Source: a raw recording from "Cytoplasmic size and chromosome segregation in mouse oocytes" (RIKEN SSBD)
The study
The authors artificially halve or double the cytoplasm of mouse oocytes, film them through meiosis I alongside controls, and ask whether cytoplasmic size matters for the spindle and for chromosome segregation.

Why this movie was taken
It is one of many recordings made to compare oocytes of different cytoplasmic size, and was not chosen for what it shows. Whether this oocyte is halved, doubled or a control was not recorded; nor was its stage at the first frame. Left panel: confocal fluorescence, a maximum projection of 11 planes 4 µm apart, so depth is lost. Markers are not named; green (EGFP channel) is probably spindle microtubules and magenta (mCherry channel) probably chromosomes. Right panel: transmitted light, middle plane only. 200 frames about 5.03 min apart, 0 to 1000 min; 9 missing frames are black. 0.119 µm per pixel, field 53 µm. Images are smoothed, gamma 0.8, with one fixed contrast per channel, so a weak channel can show mostly background; bleaching is uncorrected. Jumps of the whole field are probably the microscope re-centring.

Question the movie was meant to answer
How do the spindle and the chromosomes behave over time in an oocyte of this size, and when do any changes happen?

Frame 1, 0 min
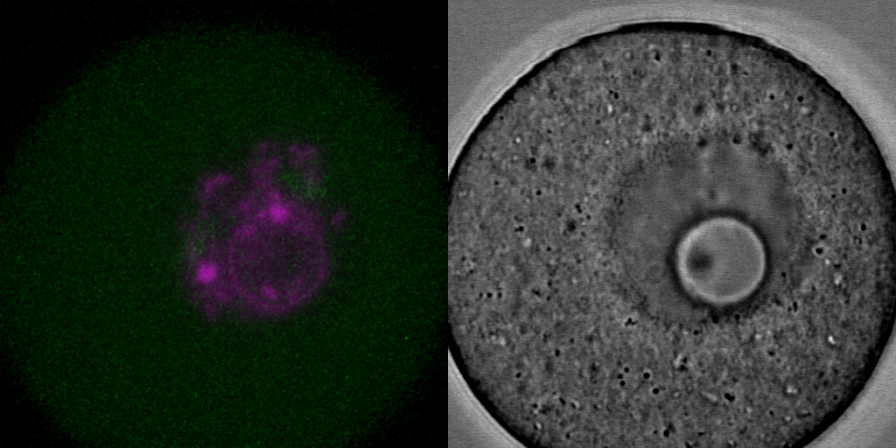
This mouse oocyte is still in prophase I arrest. Its germinal vesicle is intact: transmitted light shows a smooth nucleus about 22 µm wide, cleared of cytoplasmic granules, holding one large nucleolus. The probable chromosome marker rims the nucleolus and also forms patches and bright foci, probably clustered pericentromeric heterochromatin, so the bivalents have not yet condensed into separate bodies. The probable microtubule marker is dim and diffuse through the cytoplasm, with only faint patches near the nucleus and no spindle.

In mouse oocytes generally, rising CDK1 activity dissolves the nuclear envelope and nucleolus and condenses the chromosomes. Lacking centrioles, the oocyte builds its spindle from many microtubule-organizing centres and chromosome-driven nucleation. The bivalents align over hours, the spindle moves to the cortex, and APC/C activation lets homologues separate, half leaving in a small polar body.

The experiment asks whether cytoplasmic volume changes this: it sets the supply of spindle components, dilutes nuclear factors released at breakdown, and may weaken the checkpoint that delays anaphase. In this plane the cell is roughly 55 µm across, against 70–80 µm for typical full-grown mouse oocytes, so it may be a halved one, but one optical section cannot settle that.

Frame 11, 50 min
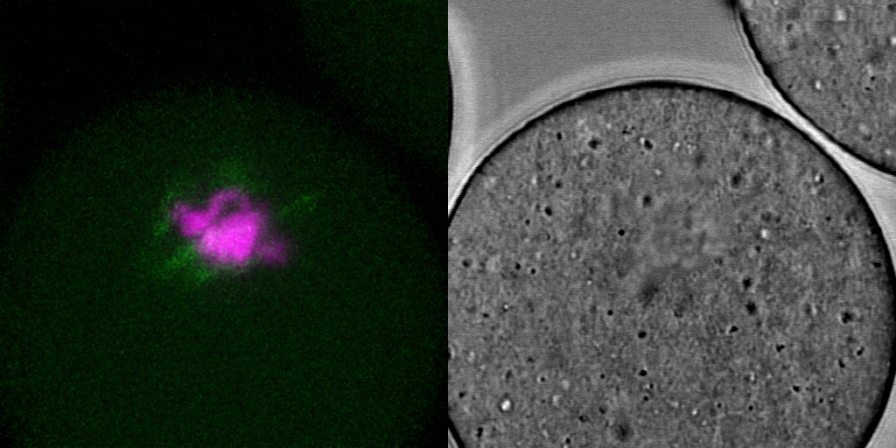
The oocyte has resumed meiosis, passing through germinal vesicle breakdown between about 15 and 20 min. First the nuclear border becomes uneven while the nucleolus persists; by 20 min the border has gone and only a granule-poor area marks the nucleus, while the chromosomes still outline a shrunken nucleolus. That rim is gone by 25 min. CDK1 probably drove this by phosphorylating lamins and pore proteins, so the earlier "arrest" was probably already ending at 0 min.

The chromosomes condense into bright rods and loops, then draw together from about 24 µm across at 15 min to a clump roughly 14 by 10 µm. Some brightening may be continued marker synthesis. A granule-poor patch still marks the former nucleus at 35 min and shrinks to a faint remnant around the chromosomes by 50 min, probably as cytoplasm mixes in.

Microtubules follow: a faint patch beside the chromosomes at 30–35 min becomes a fibrous halo with outward strands at 50 min. RanGTP and microtubule-organizing centres probably nucleate them; no bipolar spindle exists yet.

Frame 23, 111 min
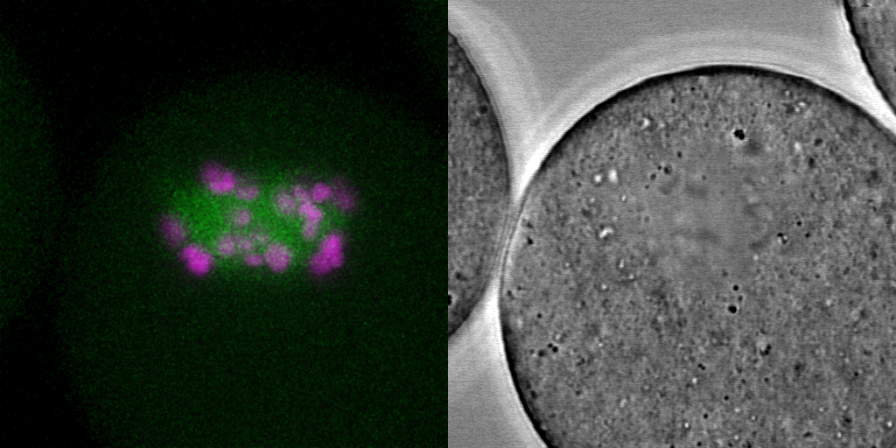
The oocyte is in prometaphase I: a growing microtubule mass opens the chromosome clump and carries the bivalents out over its surface. Microtubules are still mostly fibrous at the clump's edge at 60 min, then thicken into a denser mass by 70 min as two chromosome bodies come free. The main change falls between 70 and 90 min, when the mass elongates and the chromosomes disperse. By 111 min they span about 24 by 14 µm and resolve into many compact bodies, mostly around the rim, others projected over the middle.

Kinesin-5 sliding probably elongates the mass, while chromokinesins push chromosome arms outward. In other mouse oocytes, bivalents likewise move to the spindle surface before aligning. Here they sit even near both ends, with no plate, and focused poles are not evident, so elongation alone does not prove bipolarity.

The granule-poor remnant around the chromosomes widens with the microtubules, until a broad zone surrounds the spindle. The growing microtubule mass probably excludes organelles.

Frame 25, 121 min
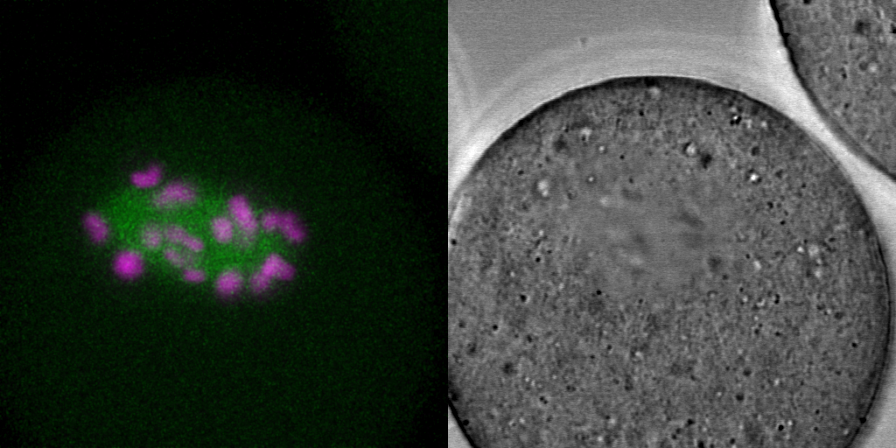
The oocyte remains in prometaphase I, and its spindle keeps lengthening while still carrying its chromosomes on the surface. The outermost bivalents move from about 23 to 26–27 µm apart, with 116 min in between. The spread is hardly any wider, so this looks like extension along one axis, probably continued kinesin-5 sliding of antiparallel microtubules. A spindle tilting into the image plane would also lengthen the projection. The long axis turns by roughly 10°, but the whole oocyte may have rotated.

The bivalents also become easier to tell apart: clustered bodies near one end separate, and several now look rod-like. Their orientations vary and some remain at both ends, so I see no sign yet that opposing pulls are aligning them. In normal mouse oocytes stable kinetochore attachments also come late, so this is not evidence of a cytoplasmic-size defect.

The spindle stays off-centre within its granule-poor zone; its apparent displacement mostly follows the whole cell, so migration toward the cortex is not evident.

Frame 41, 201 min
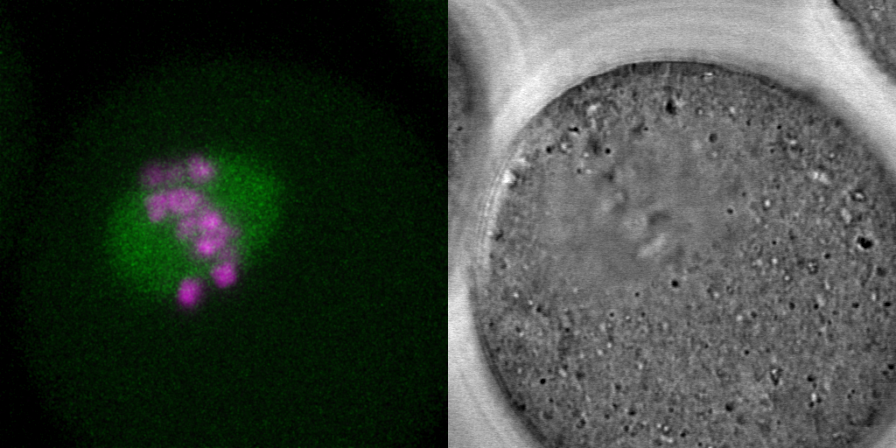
The oocyte is congressing its chromosomes on a spindle that now looks bipolar. Bivalents stay scattered along the spindle surface through 146 min, spanning about 25 µm. Between 146 and 176 min they leave the ends and gather within about 13 µm of the middle, exposing microtubules beyond them on both sides. By 201 min they form a ragged band across the spindle, with some bodies still out of line, so this is late prometaphase rather than a finished plate.

Several bivalents lie lengthwise along the axis at 176 min, probably as kinetochores engage opposite poles; kinesins such as CENP-E may also carry them inward.

The spindle's projected length falls from about 28 to 22 µm after 161 min while its axis swings by roughly 40°. Real compaction, perhaps through pole focusing, or tilt in depth could explain the shortening. The spindle's centre stays about 8–9 µm from the cell centre and its nearer end roughly 10 µm from the cortex, so no migration is seen.

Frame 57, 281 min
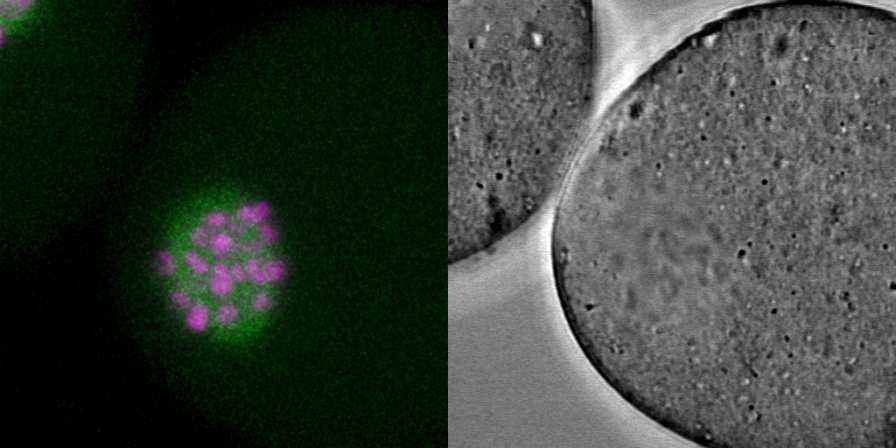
The oocyte completes most of its chromosome alignment, reaching a nearly finished metaphase I plate that then turns face-on to us. At 216 min most bivalents stack into a band about 6–7 µm thick across a roughly 22 µm spindle, with one outlier at its edge. The band broadens at 226–241 min, which could be tilt or oscillation of bivalents whose attachments are still being corrected.

By 256 min the spindle projects as a disc about 16–17 µm wide, filled with separate bodies. At best about 18–19 can be told apart, close to the mouse's 20 bivalents given some overlap. This is probably rotation rather than scattering, because the single transmitted plane now catches many of them together, as a plate lying in that plane should. The oocyte may have rolled or the spindle may have swung inside it.

No homologue separation is evident, so the checkpoint is probably still restraining APC/C. During the turn the spindle's centre also moves outward in projection, from about 8–10 to 12–13 µm from the cell centre. Rolling could expose an offset hidden in depth, and with the axis pointing in depth, neither spindle length nor movement of a pole toward the cortex can be judged.

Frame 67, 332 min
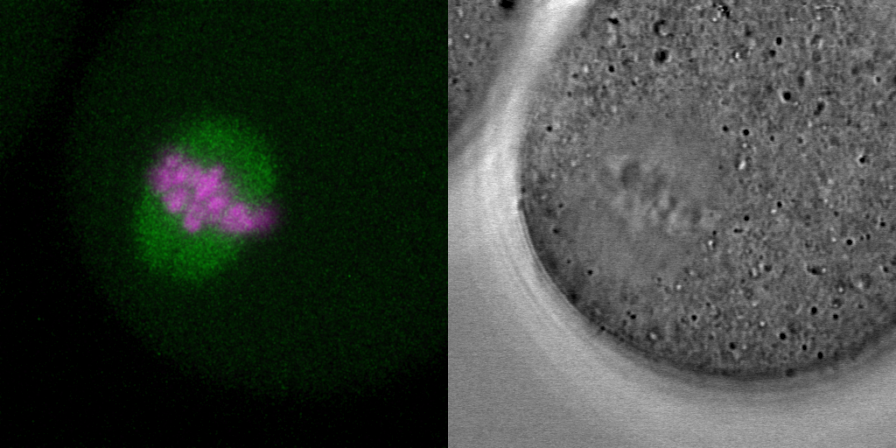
The oocyte is holding metaphase I while its spindle rolls from face-on to nearly side-on. The bivalent disc seen at 281–296 min narrows from 307 min and by 332 min is a band about 15 µm long and 6–7 µm thick, with microtubules on both sides. This supports the earlier reading of a rotated plate rather than chromosome scattering. The oocyte and its neighbour also shift, so the whole cell may have rolled.

One bivalent lies about 6 µm toward one pole at 307 min and is back in the band by 332 min. It may have been re-oriented and pulled back, perhaps after Aurora kinases destabilized a faulty attachment, though a rim bivalent on a tilting plate could look similar.

The spindle now projects about 20 µm long with broad, rounded ends, close to its earlier aligned length. Its nearer end points toward cortex roughly 6–7 µm away, but tilt and depth make migration uncertain. The homologues remain together, so anaphase has not begun.

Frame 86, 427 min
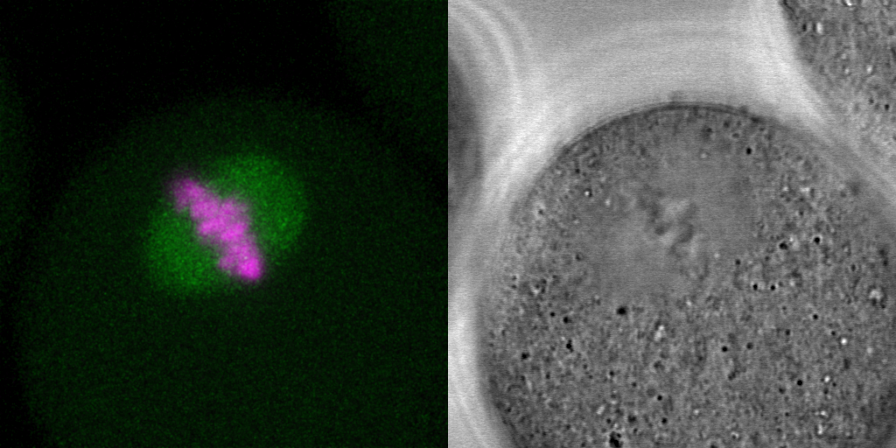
The oocyte is still holding metaphase I, about 6.7 hours after nuclear breakdown, and its plate looks tighter than before. The plate keeps rocking: the bivalents open into a partly face-on view at 412 min, then close into a nearly straight band by 427 min. More bodies enter the single transmitted plane at 412 min, so this is mostly tilt. One body stands apart from the rest at 342, 377 and again at 412 min, so a few attachments may still be turning over, or rim bivalents are exposed by the tilt. The band is now about 15 µm long and 4–5 µm thick, against 6–7 µm earlier, probably because bi-oriented bivalents are under balanced tension, though a more exactly side-on view also thins it. Homologues remain together, so separase is probably still inhibited.

The spindle stays about 20–21 µm long. Its gap to the nearest cortex widens in projection to about 12 µm by 382 min, then falls to roughly 7 µm. Actin-driven migration may be starting, but the opposite pole was about this close at 332 min, so cell rolling could explain it.

The transmitted outline at 347–362 min is about 50 µm across but lies off the equator; the projected cytoplasm is about 54 µm wide, which still favours a halved oocyte without proving it.

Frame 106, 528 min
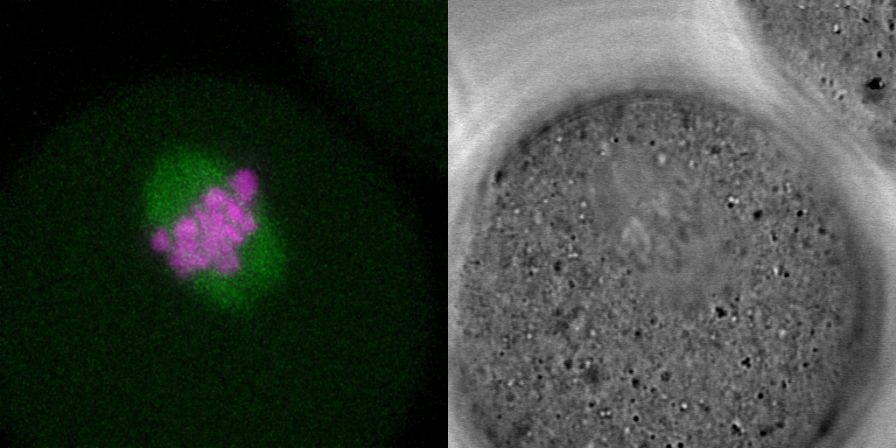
The oocyte is still holding metaphase I, about 8.5 hours after nuclear breakdown. Its spindle keeps a projected length of roughly 20–22 µm and the bivalents remain between the two halves, with no separating homologue sets or polar body. Separase is therefore probably still inhibited, although in other mouse oocytes this timing alone would not indicate arrest.

The plate bends but stays mostly 5–6 µm thick through 503 min, loosening briefly near 482 min, then broadens to about 8–9 µm by 528 min, with rounded bivalents resolving and some projecting at its edges. Meanwhile the spindle rocks: its axis swings back by about 40° between 462 and 482 min, then turns the other way by roughly 80–90° by 528 min. Tilt is a likely cause of the broadening: a modest tilt widens a disc-shaped plate while barely shortening the spindle. Some bivalents may also be losing alignment, so the earlier tightening was not a lasting step toward anaphase.

The spindle lies roughly parallel to the nearest cortex at 462–492 min, then turns one pole to within about 7–8 µm of it. Its centre moves no farther outward, which weakens the suggestion that migration had begun.

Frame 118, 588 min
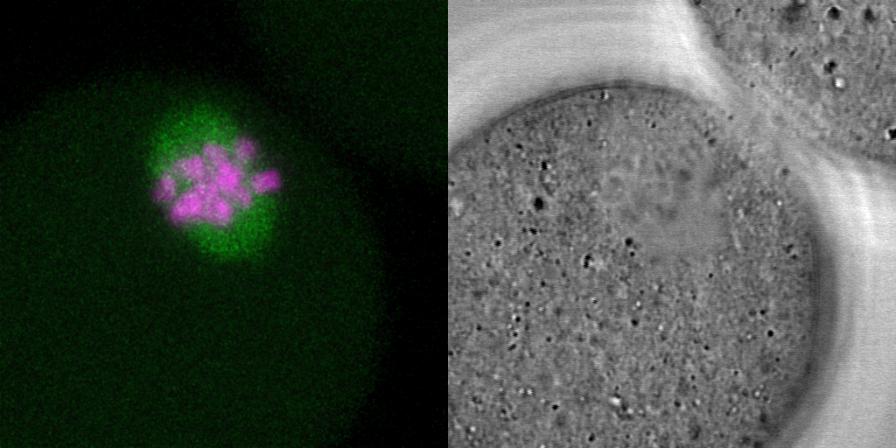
The oocyte is still holding metaphase I, about 9.5 hours after nuclear breakdown, and its plate is intact. The bivalents close into a band about 15 µm long and 5–6 µm thick at 548–558 and 573–578 min, opening briefly between, then open by 588 min into a disc of separate bodies about 15 by 11 µm, while the spindle shortens in projection only from about 21 to 19 µm. Such fast, reversible opening, with microtubules still on both sides and no paired homologue sets, fits tilt rather than scattering or anaphase. The broadening at 528 min was therefore probably mostly tilt too, not lost alignment.

After 558 min the spindle lies farther off-centre. Its centre goes from about 8 to 15 µm from the estimated cell centre, and the nearer pole's gap to the cortex falls from roughly 8–9 to 3 µm in projection. Actin-driven migration could explain this, but granules also shift across the cell, so rolling could expose an offset previously hidden in depth.

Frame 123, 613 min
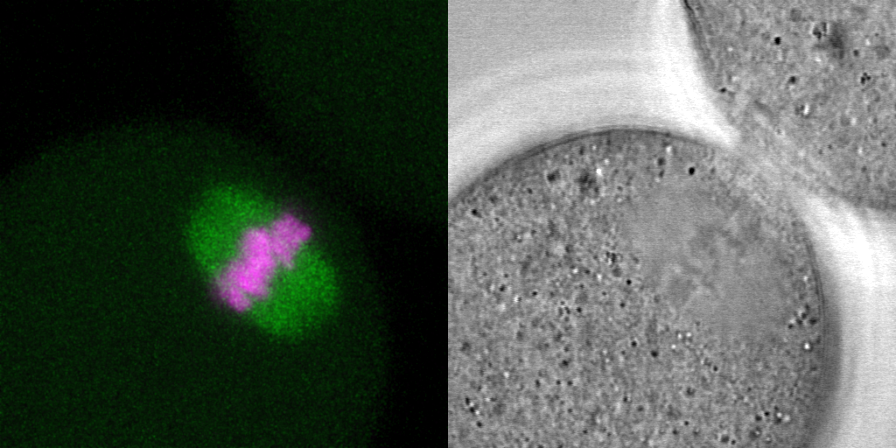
The oocyte is still holding metaphase I, nearly 10 hours after nuclear breakdown, and its spindle rolls back to an almost side-on view. The bivalents briefly fall into two loose rows at 598 min, which could pass for separating homologues. By 603 min they are closing together again, and by 613 min they form one band about 14 µm long and 5–6 µm thick. A tilted plate with most bivalents around its rim would look like this, so separase is probably still inhibited. The spindle's projected length rises together with the closing, from about 18 to 22 µm, as expected from untilting. The plate is kinked, with a group at its cortical end offset toward one pole, perhaps from uneven pulling on those bivalents.

The spindle's axis swings by roughly 40°, mostly after 603 min, leaving it nearly parallel to the nearest cortex. Its centre stays about 14–15 µm off the estimated cell centre, which strengthens the case for a real offset. However, the pole that came within about 2 µm of the cortex is now about 6 µm away, so it was not stably anchored there.

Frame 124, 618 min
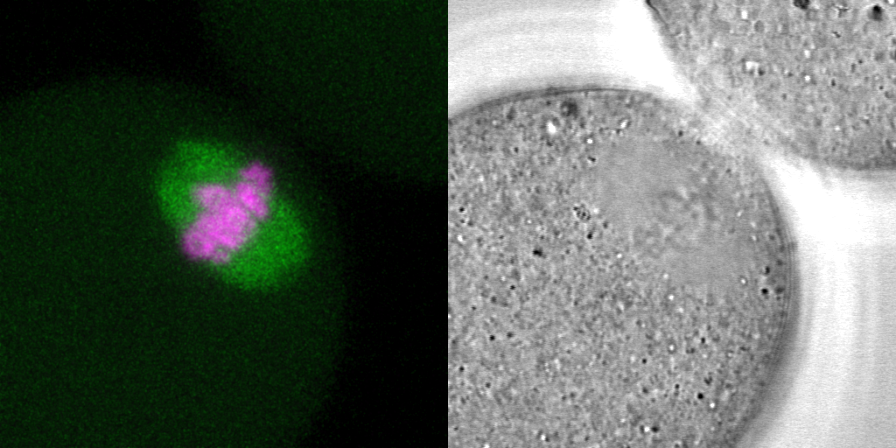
The oocyte is still in metaphase I or, at most, on the very edge of anaphase: its plate loosens within one 5-minute step, but no paired homologue sets appear. The bivalent band stays about 14 µm long but widens from 5–6 to about 8 µm at its bulkiest part, where a lobe now projects toward one pole. The group at the cortical end remains partly set off from the rest, so the kink persists.

A small tilt is a likely cause, since rounded bodies fill a broader patch of the transmitted plane while the spindle stays about 22 µm long. Alternatively, a few bivalents may be shifting poleward through unbalanced pulling, or the first homologues may be starting to part as separase cleaves cohesin on their arms. One frame cannot distinguish these.

The spindle keeps its axis and its distance from the cortex; the oocyte and neighbour shift together, so this apparent movement is not migration.

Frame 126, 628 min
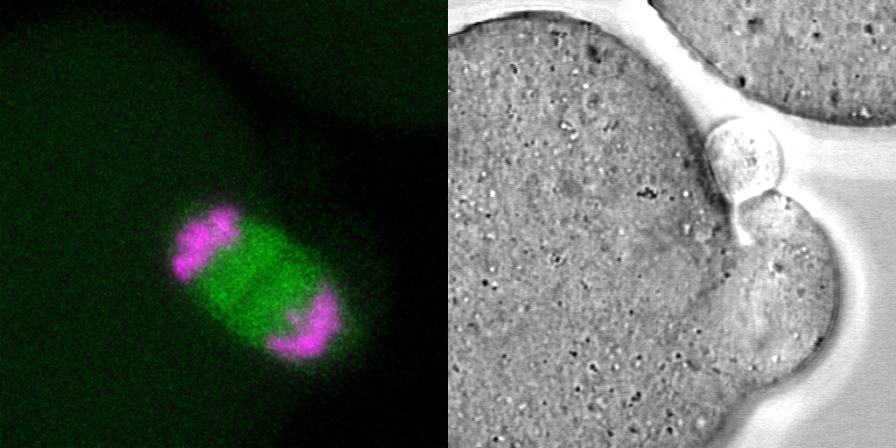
The oocyte enters anaphase I between 618 and 623 min, about 10 hours after nuclear breakdown, so APC/C has probably released separase to cleave cohesin along the chromosome arms. The loosening at 618 min may have been its first sign. Homologue sets are about 10–11 µm apart at 623 min and 16 µm by 628 min. The spindle lengthens only from about 22 to 23–25 µm in projection, so most of this is movement toward the poles (anaphase A). Microtubules span the space between the sets, probably becoming the midzone, and a dim line already crosses its middle at 628 min. No chromosome is clearly left behind, but equal partition cannot be judged.

At the same time the spindle turns out through the cortex. Its axis stands about 80° from the cell's radius at 618 min, roughly 45° at 623 min and 25° at 628 min, as the oocyte body swings around it and its middle moves from about 15 to 24 µm off the cell centre. Rolling of the whole cell cannot readily change that relation. In other mouse oocytes, F-actin pushes the spindle outward again once CDK1 falls, making the membrane protrude (PMC6168559).

The cortex already bulges at 623 min. By 628 min a granule-poor bulge about 20 µm wide, the forming polar body, encloses the outer set, with clefts on both sides of a still-open neck. A separate 9 µm bleb contains no visible chromosomes; it may be a second protrusion raised over the other set while the spindle lay along the cortex, as mouse eggs form in meiosis II (PMC6168559).

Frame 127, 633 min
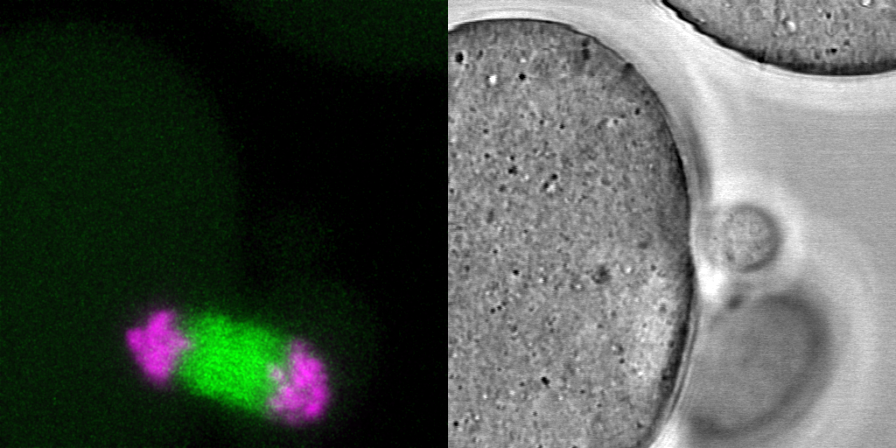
The oocyte is in late anaphase I, and its segregation is slowing while the microtubules between the homologue sets become denser. The sets' centres part only from about 16 to 17–18 µm. The midzone brightens and narrows slightly, from about 13 to 11 µm. It is probably bundling into an antiparallel array, with PRC1 and kinesin-4/-6 motors crosslinking it and spindle elongation adding the last separation, although a change in tilt or depth could contribute.

The midzone now straddles the edge of the oocyte, with one set inside and the other over the polar body, as expected if it marks the division site. The spindle's middle projects about 29 µm from the cell centre, beyond the oocyte's own edge, and its axis lies within about 20° of the cell's radius, so the outward turn is nearly complete. The polar body and bleb have left the transmitted focal plane, and the axis has swung about 25° in view, so the cell has probably rolled as well. The unbroken oocyte edge here is therefore not proof of abscission.

A small chromosome body trails about 3 µm behind the outer set, as one did at 628 min. It could be a late homologue or a trailing arm, and it remains close to its set.

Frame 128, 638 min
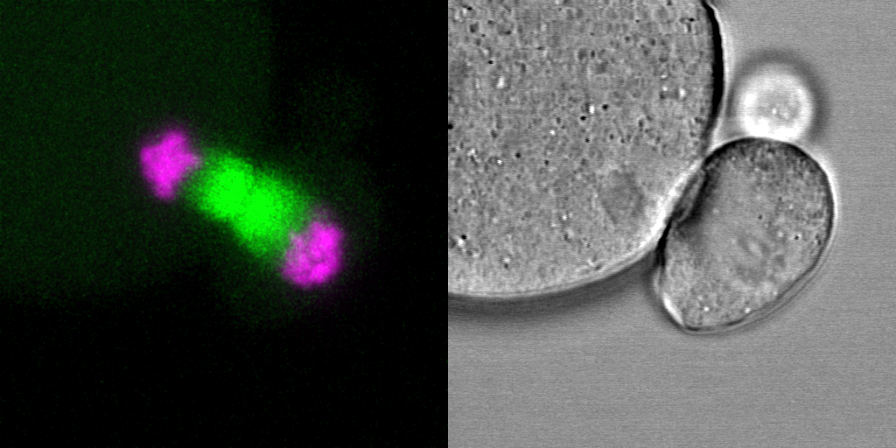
The oocyte is moving from late anaphase I into telophase I: its spindle midzone narrows as the polar body is pinched off. The midzone tapers from about 11 to 7–8 µm at its waist, where the fine dim line first seen at 628 min shows again, slightly notched, between two bright halves. That line falls on the boundary between oocyte and polar body. It probably marks packed antiparallel overlaps, where crosslinkers such as PRC1 gather and an ingressing actomyosin ring squeezes the bundle into an early midbody. The midzone is bright enough to reach the display limit, so further brightening cannot be judged. Microtubules still span the boundary, so abscission is not shown.

The homologue sets' centres part from about 17–18 to 20–21 µm, probably through midzone sliding, though less tilt could contribute. The spindle now points almost straight outward along the cell's radius. The trailing body is no longer distinct and has probably rejoined the outer set, which argues against a lasting laggard.

The polar body, back in focus, measures roughly 23 by 17 µm, large beside an oocyte about 53 µm across. The chromosome-free bleb persists.

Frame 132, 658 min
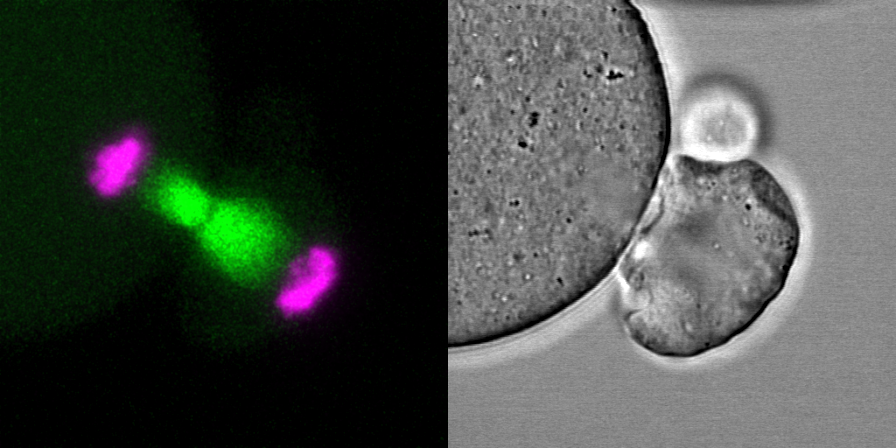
The oocyte is in telophase I, and its central spindle is lengthening while being squeezed into a midbody-like bridge. The homologue sets part in projection from about 21 to nearly 26 µm by 648 min, then add under 1 µm. That exceeds the roughly 22 µm metaphase spindle, so movement toward the original poles cannot explain it all; antiparallel sliding probably drives the rest (anaphase B).

The midzone's waist narrows steadily from about 7–8 to 3–4 µm, and its dim line persists at the oocyte–polar body boundary, supporting ring constriction around packed overlaps. Microtubules stay broader on the polar-body side than in the oocyte, and clear gaps open between them and both chromosome sets, probably as the remaining half-spindles disassemble. Abscission is still not shown.

The outer set quickly flattens into a curved plate and the inner set also compacts; neither leaves visible laggards. The polar body's outline becomes lobed by 653–658 min, suggesting continued cortical contraction.

